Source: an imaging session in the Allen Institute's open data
# Inhibition in visual cortex follows the legs, the screen, and something else

The mouse in this session ran in bursts, about 500 of them in an hour, and the inhibitory neurons of its primary visual cortex rose and fell with the bursts. Four cells in five followed running speed. Two dozen cells that hardly did so stood out for another reason. Most of them lay in a thin band near the bottom of the outermost cortical layer, and every few minutes they surged together, sometimes for a minute, whether the animal was running or standing.

The wider population divided by what was on the screen. Cells near the surface tended to climb when a picture went missing, while deeper cells tended to rise with the pictures. Inhibitory activity in this small block of cortex therefore carried at least three different signals. The cells also marked changes of picture clearly, although the mouse, whose job was to report those changes, let most of them pass.

## The circuit and the experiment

Other work has established a division of labour among cortical inhibitory neurons. Parvalbumin cells inhibit the cell bodies of excitatory neurons, and somatostatin cells inhibit their dendrites. VIP cells, named for a peptide they make, mainly inhibit somatostatin cells, which inhibit them in return. Neurogliaform cells, common in layer 1, spread slow inhibition widely. Chandelier cells contact the start of the axon, where spikes begin.

In this four-month-old female mouse, inhibitory neurons of every class were targeted with the calcium indicator jGCaMP8s. A two-photon microscope followed them for 75 minutes at eight depths, from 36 to 296 µm, in a column 400 µm wide. That spans roughly layers 1 to 3. The results rest on 358 cells, after setting aside noisy cells, cells at the edge of the view and cells seen twice at neighbouring depths. Activity is given as a percentage of each cell's own average fluorescence. The recording does not reveal any cell's molecular class, so every identification below is a guess. No pupil or eye measurements were available.

The mouse saw five minutes of grey screen, an hour of flashed photographs, five more minutes of grey, and ten repeats of a short film. Each photograph appeared for a quarter of a second, every three quarters of a second, and repeated until another of the eight replaced it. Licking after a change earned water. About one flash in 27 was left out. In the usual sequence of this protocol, these photographs are a second set, introduced after training and seen in at least one earlier session.

## Two dozen cells surge together and largely ignore running speed

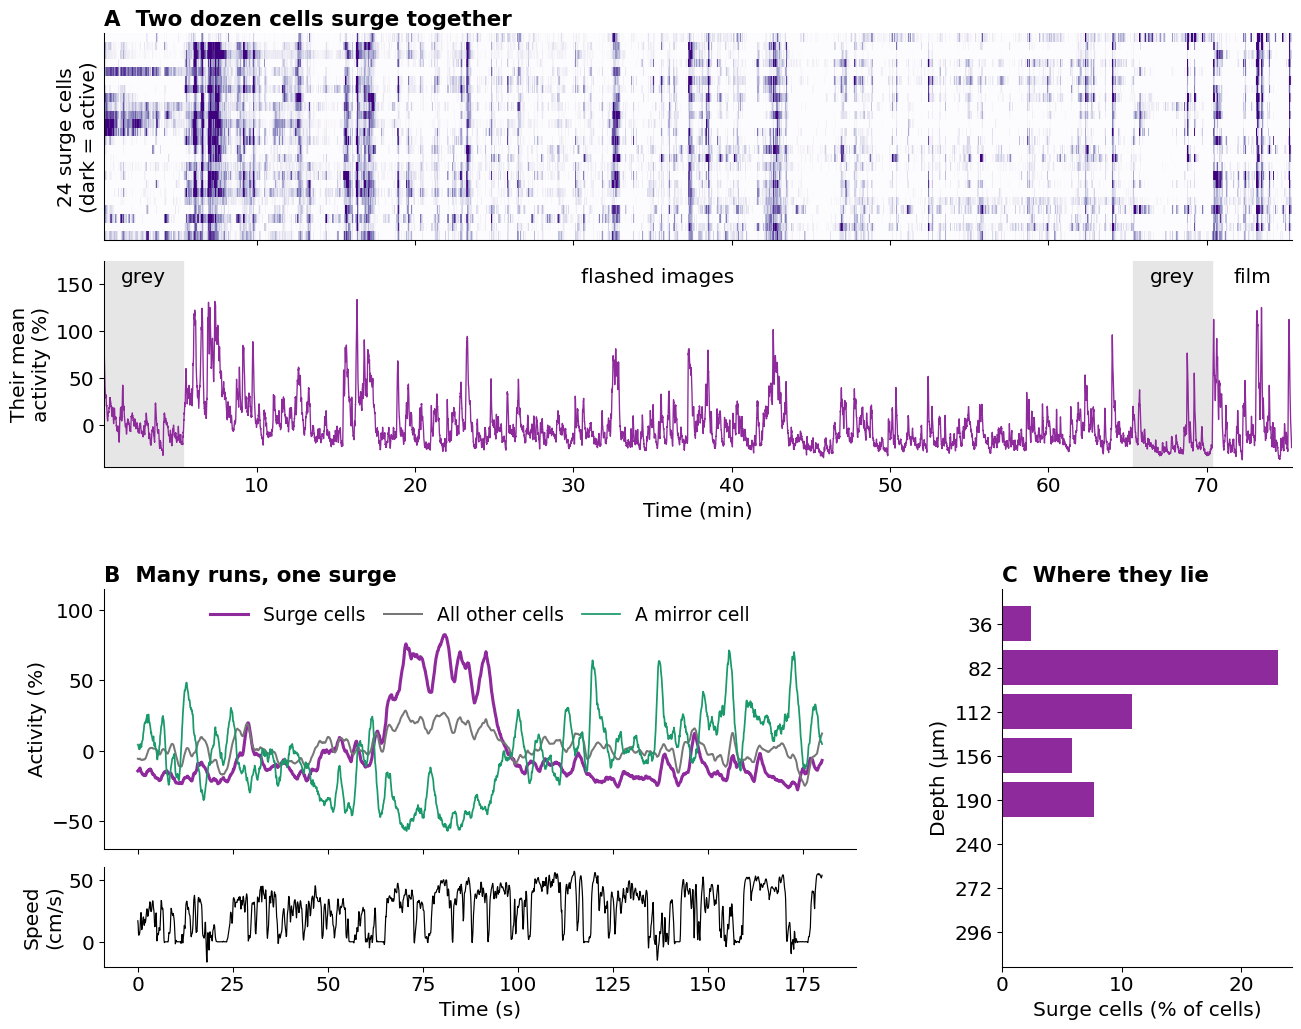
The 24 surge cells rose well above their usual level in 28 episodes, which filled about a tenth of the session (panel A). The median episode lasted 8 seconds and the longest 69. During an episode their activity climbed by 66% on average. The other inhibitory cells were carried along more weakly, by 16%, and those below 200 µm by only 5%.

The surge cells had an address. They made up 12 of the 52 cells at 82 µm and 5 of the 46 at 112 µm, near the expected border of layers 1 and 2. None of the 128 cells at 240 µm or deeper belonged to the group (panel C). Sideways distance hardly mattered. Over seconds, two surge cells had an average correlation of 0.59, and pairs more than 200 µm apart still reached 0.57. Other cells at the border depths averaged 0.32. The group's edges were soft: either half of the task alone yielded 18 or 32 members, whose correlation held at 0.5 or more in the other half.

Other groups were just as synchronous, but they followed running, and this one was singled out because it did not. Running predicted 48% of the variation in the mean activity of the remaining cells, and none of it in the surge cells. The mouse averaged 21 cm/s during surges and 19 cm/s between them. Ordinary licking did not predict the surges either, although the group rose by 28% on average after the mouse's 14 long bouts of licking. The choice of picture explained only 8% of the group's variation. Nor were the surges stray light from the surrounding mesh of fibres, which brightened by only 19%.

The surges seemed to favour beginnings. The cells were surging for 65% of the first three minutes of the task, which also brought five free drops of water, against 8% of the rest of it and 3% of the grey periods. They surged again as the film began. Their level before a change did not reliably predict whether the mouse would report it.

The best guess at a driver is a form of arousal, or an unrecorded movement, that running speed does not capture, delivered by a shared input. Chandelier cells are a plausible identity. In other studies they sit at the border of layers 1 and 2, are unusually synchronous, and track the pupil more closely than running, sometimes becoming active in a stationary mouse (Schneider-Mizell and colleagues, 2021; Seignette and colleagues, 2024). Against this, chandelier cells in those studies did correlate with running. Perhaps a mouse that runs this habitually does so without becoming much more aroused. If the guess is right, nearby excitatory neurons receive a common input to their axons for seconds to a minute at a time, though the second study found that it inhibits them only weakly.

## Two cells mirror the surges

The two most unusual cells did the opposite. One, at 190 µm, dropped in all 28 episodes, by 39% on average (green in panel B above). The other, at 296 µm, dropped in 27 of them, by 27%. A handful of other cells also fell, but by less and in fewer episodes.

The drops were visible in the two cells' raw fluorescence while the tissue around them grew brighter. They held in both halves of the task and when only running periods were compared. A shift of focus is an unlikely cause, since it should dim many cells as it brightens others.

The deeper mirror cell is especially telling, because it followed running closely, with a correlation of 0.62. It rose with running and fell with surges, so the two are unlikely to be different strengths of one signal. Inhibitory subtypes are known to differ in the sign of their response to brain state, and those that prefer rest express more inhibitory receptors for acetylcholine (Bugeon and colleagues, 2022). Such receptors could explain the mirror cells, as could inhibition from neighbours recruited in the surge. Two cells are too few to define a type.

## Upper cells fill the gaps, deeper cells follow the pictures

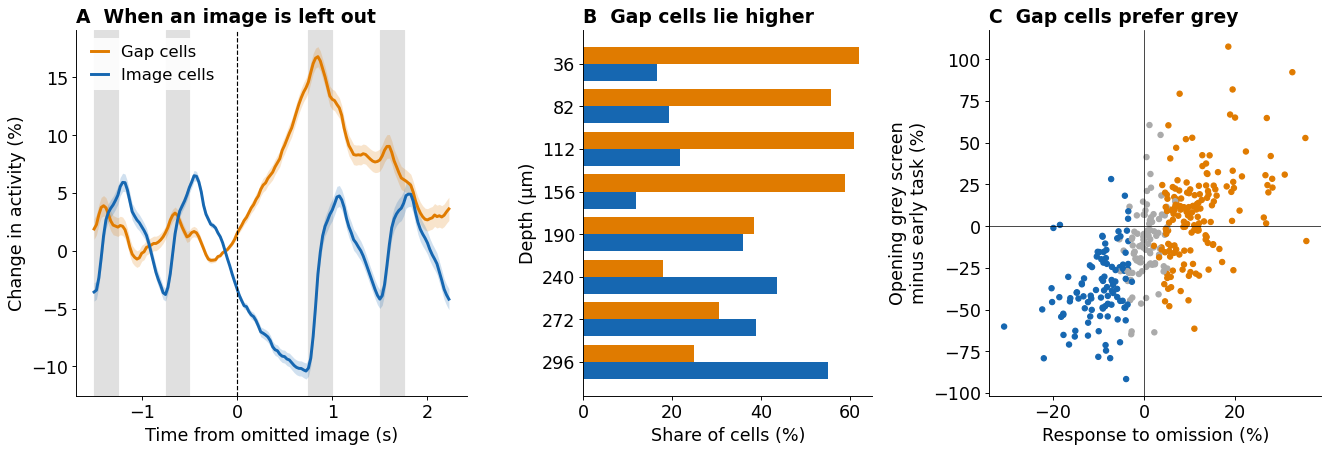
When a flash was left out, the population split (panel A, where grey bars mark pictures). In 160 cells, 45% of the total, activity climbed through the blank, by 12% on average, and turned down shortly after the next picture arrived. Call these gap cells. Another 105 cells, or 29%, rose with the flashes and sank by 10% when one was missing. Call these image cells. A cell's response was highly repeatable, with a correlation of 0.94 between its averages over alternate omissions. The two labels nevertheless mark the ends of a continuum, and they cut across the surge group.

The balance reversed with depth (panel B). Down to 156 µm, 59% of cells were gap cells and 17% were image cells. At 190 µm the two were about equal. From 240 µm down, 25% were gap cells and 45% were image cells. A missing picture thus shifts inhibitory activity toward the surface, as well as changing its amount.

VIP cells are known to ramp up during omissions of familiar pictures, and to do so very little with novel ones (Garrett and colleagues, 2020). By that measure this circuit seems already to have treated the second picture set as familiar, and the ramp did not grow over the hour. Many gap cells are probably VIP cells, and many image cells somatostatin or parvalbumin cells. But 26 of the 42 cells at 36 µm were gap cells too. VIP cells are a minority in layer 1, so the ramp probably extends to other classes.

## The gap cells mostly prefer a blank screen

A response to a missing picture looks like surprise. Much of the evidence here favours something simpler: pictures hold these cells down, and a blank lets them recover.

The climb began before the missing picture was due, and it started in ordinary intervals too. More tellingly, a cell's omission response was predicted by how much it favoured the opening grey screen over the first minutes of the task, with running present in both (panel C above; rank correlation 0.70). That grey screen came before any flash had been shown that day, and seven gap cells in ten preferred it. The relation held at every depth. It held equally for the closing grey screen (0.71), which argues against slow drift in the recording. The film, which has no gaps, reversed it: 92% of gap cells were less active during the film than during the preceding grey, while 74% of image cells were more active.

The sizes roughly fit as well. In a running mouse, gap cells ended an omission 26% above their session average, though still climbing. Running in front of the two grey screens held them at 26% and 22%. Other work has found that VIP cells prefer weak contrast and are suppressed by strong contrast, with somatostatin cells doing the reverse (Millman and colleagues, 2020). Mutual inhibition between the two could produce this seesaw.

Two observations complicate that account. When the flashes stopped for good, gap cells overshot, averaging 43% during running in the first half minute before settling to 16%. That single event could be a rebound, or a response to the end of the task. Also, most of the omission ramp survived in a still mouse (about 10%, against 13% in a running one), although the image cells' fall shrank from 14% to about 4%. The image cells recorded here are therefore unlikely to be the only thing holding gap cells down. Expectation may contribute, but most of the pattern does not require it.

## Running sustains the image cells mainly when there is something to see

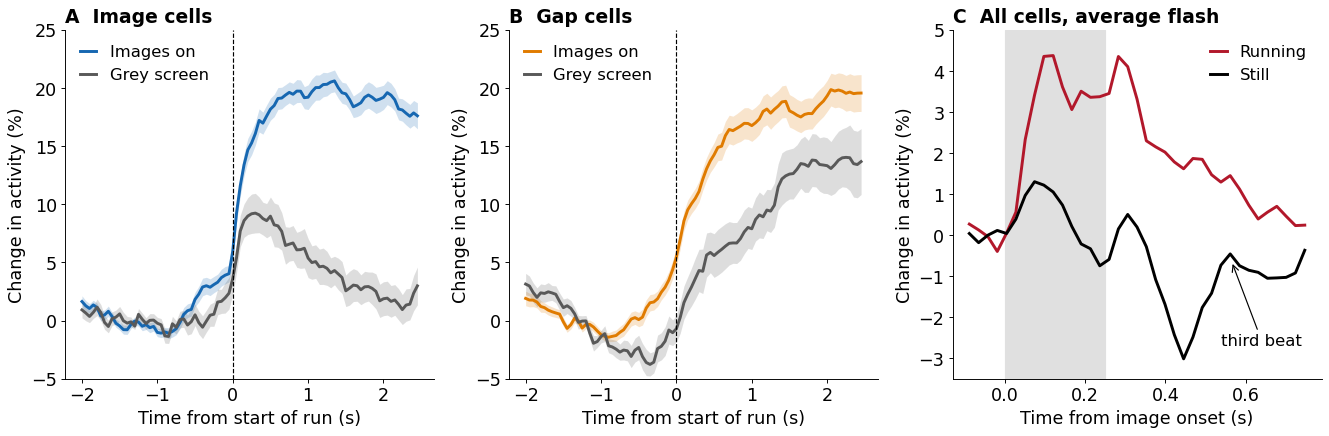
Activity rose with running in 293 cells and fell with it in about one cell in twenty. Because this mouse started and stopped so often, the same act could be compared in front of different screens.

With pictures flashing, the start of a run lifted the image cells by 19%, and they stayed up (panel A; 76 starts). On a grey screen, at nearly the same speed, they jumped by 9% within a third of a second and then sank back to 2% by two seconds (21 starts). Over those same two seconds the gap cells climbed steadily to 13% (panel B). Gap cells were lifted on either screen, somewhat more with pictures.

Running also enlarged the response to each flash. Image cells rose by 6.6% per repeated picture in a running mouse and by only about 1% in a still one. Yet stillness did not blind the population. Each picture set up its own pattern of activity across the cells, which lingered in their calcium from one flash to the next. Which of the eight was showing could be read from that pattern on 99% of held-out flashes during running, and on 95% during stillness. Guessing would give about 13%.

Somatostatin cells are known to follow running during visual stimulation but hardly at all in darkness, whereas VIP cells follow it in both (Pakan and colleagues, 2016). The match is imperfect, because on a grey screen most somatostatin cells still follow running (Dipoppa and colleagues, 2018). The time course here suggests one way that vision could change the effect of running. Movement first excites both populations. Without visual drive, the slower gap cells then gain the upper hand and push the image cells back down. With visual drive, the image cells hold their ground. This is an inference from timing: no connection was tested, and the image cells' input might simply fade.

## In a still mouse, a flash leaves a dip and a third beat

Stillness changed the shape of the visual response too (panel C above). During running, a flash produced a peak after the picture appeared, a second as it vanished, and a slow decline. During stillness the same two peaks came at about 0.07 and 0.31 seconds. The population then dipped 3% below its starting level and bounced back to a third peak at 0.56 seconds, making roughly four beats per second. The third beat came when nothing was happening on the screen and the wheel was motionless.

That beat was small, standing 1.0% above the average of the moments on either side, against 0.1% during running, and most of its height was recovery from the dip. It appeared at all eight depths and was individually reliable in dozens of cells. It was twice as large in the surge cells, and also in the surrounding mesh of fibres, from which faint cells may borrow some of it. Four of the pictures evoked it clearly and four barely did, which argues against a mechanical artefact.

Electrical recordings have shown that visual stimuli can set off 3 to 5 Hz oscillations in mouse visual cortex, particularly once the stimuli are familiar (Einstein and colleagues, 2017; Gao and colleagues, 2021). The third beat may be one cycle of that rhythm, seen in the inhibitory cells. But no fourth beat was detectable when the next picture was omitted, and the picture's onset and offset were themselves a quarter of a second apart. A single rebound from the offset would explain it equally well.

## The cells mark changes that the mouse does not report

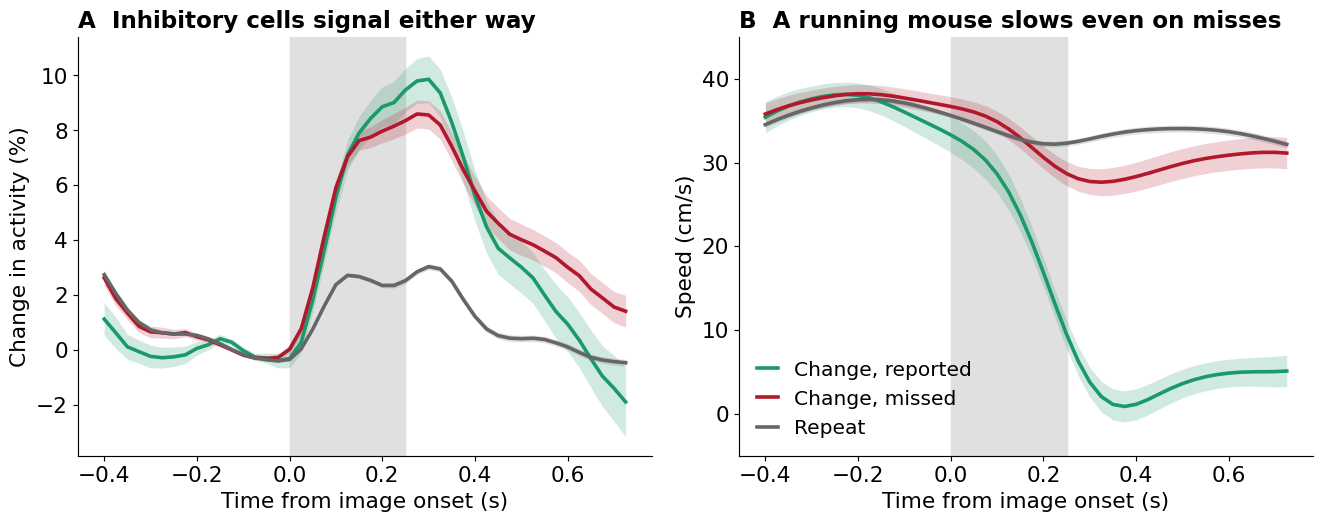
The mouse performed poorly. It reported 49 of 285 changes, falling from 31% in the first half hour to 7% in the second. It also licked on 4 of 42 sham changes. Even water drew little response: 42 of 54 rewards were followed by no more than two recorded licks within three seconds. Either the mouse had little interest in drinking, or some licks went undetected.

Its inhibitory neurons were much more dependable. Three quarters of them responded more to a picture when it had just replaced another than when it was repeating. In the first quarter second, the population rose by 2.7% for a repeat, 8.1% for a reported change and 7.5% for a missed one (panel A). Reported and missed changes did not differ reliably, even after allowing for picture, speed and time in the session. A smaller change response survived in a still mouse, so it was not simply a by-product of braking. It probably arises because inputs carrying the repeated picture have adapted, while those carrying the new one are fresh.

On held-out single flashes, the population distinguished a missed change from the preceding repeat 78% of the time, where chance is 50%. For reported changes the figure was 91%, but these came mostly early in the task, when missed changes were easier to read too. After allowing for picture, speed and time, the advantage shrank to about five points and was no longer reliable.

The legs hint that some missed changes were registered. A running mouse slowed by 9 cm/s after changes that drew no lick, against 3.5 cm/s after repeats (panel B), though the difference was clear only in the first half hour. It slowed just as much when a flash was left out, so this may be a reaction to any break in the sequence. Most missed changes evidently reached visual cortex. Whether the mouse then failed to notice them or declined to lick, the recording cannot say.

## What the session leaves open

Hardly any cell was indifferent to the screen. Of 423 cells, counting the noisy ones, only one showed no detectable response to flashes, changes, omissions or the film, and that faint cell still followed running. This figure is generous. Thousands of flashes expose tiny effects, faint cells borrow light from their surroundings, and a cell that was always dark would have been overlooked.

These results come from one mouse on one day, without a view of the excitatory neurons being inhibited. They yield two testable predictions. Molecular labelling should find a distinct class, perhaps chandelier cells, among the surge cells at the border of layers 1 and 2. And a camera on the eye should see the pupil widen during surges, whatever the legs are doing.

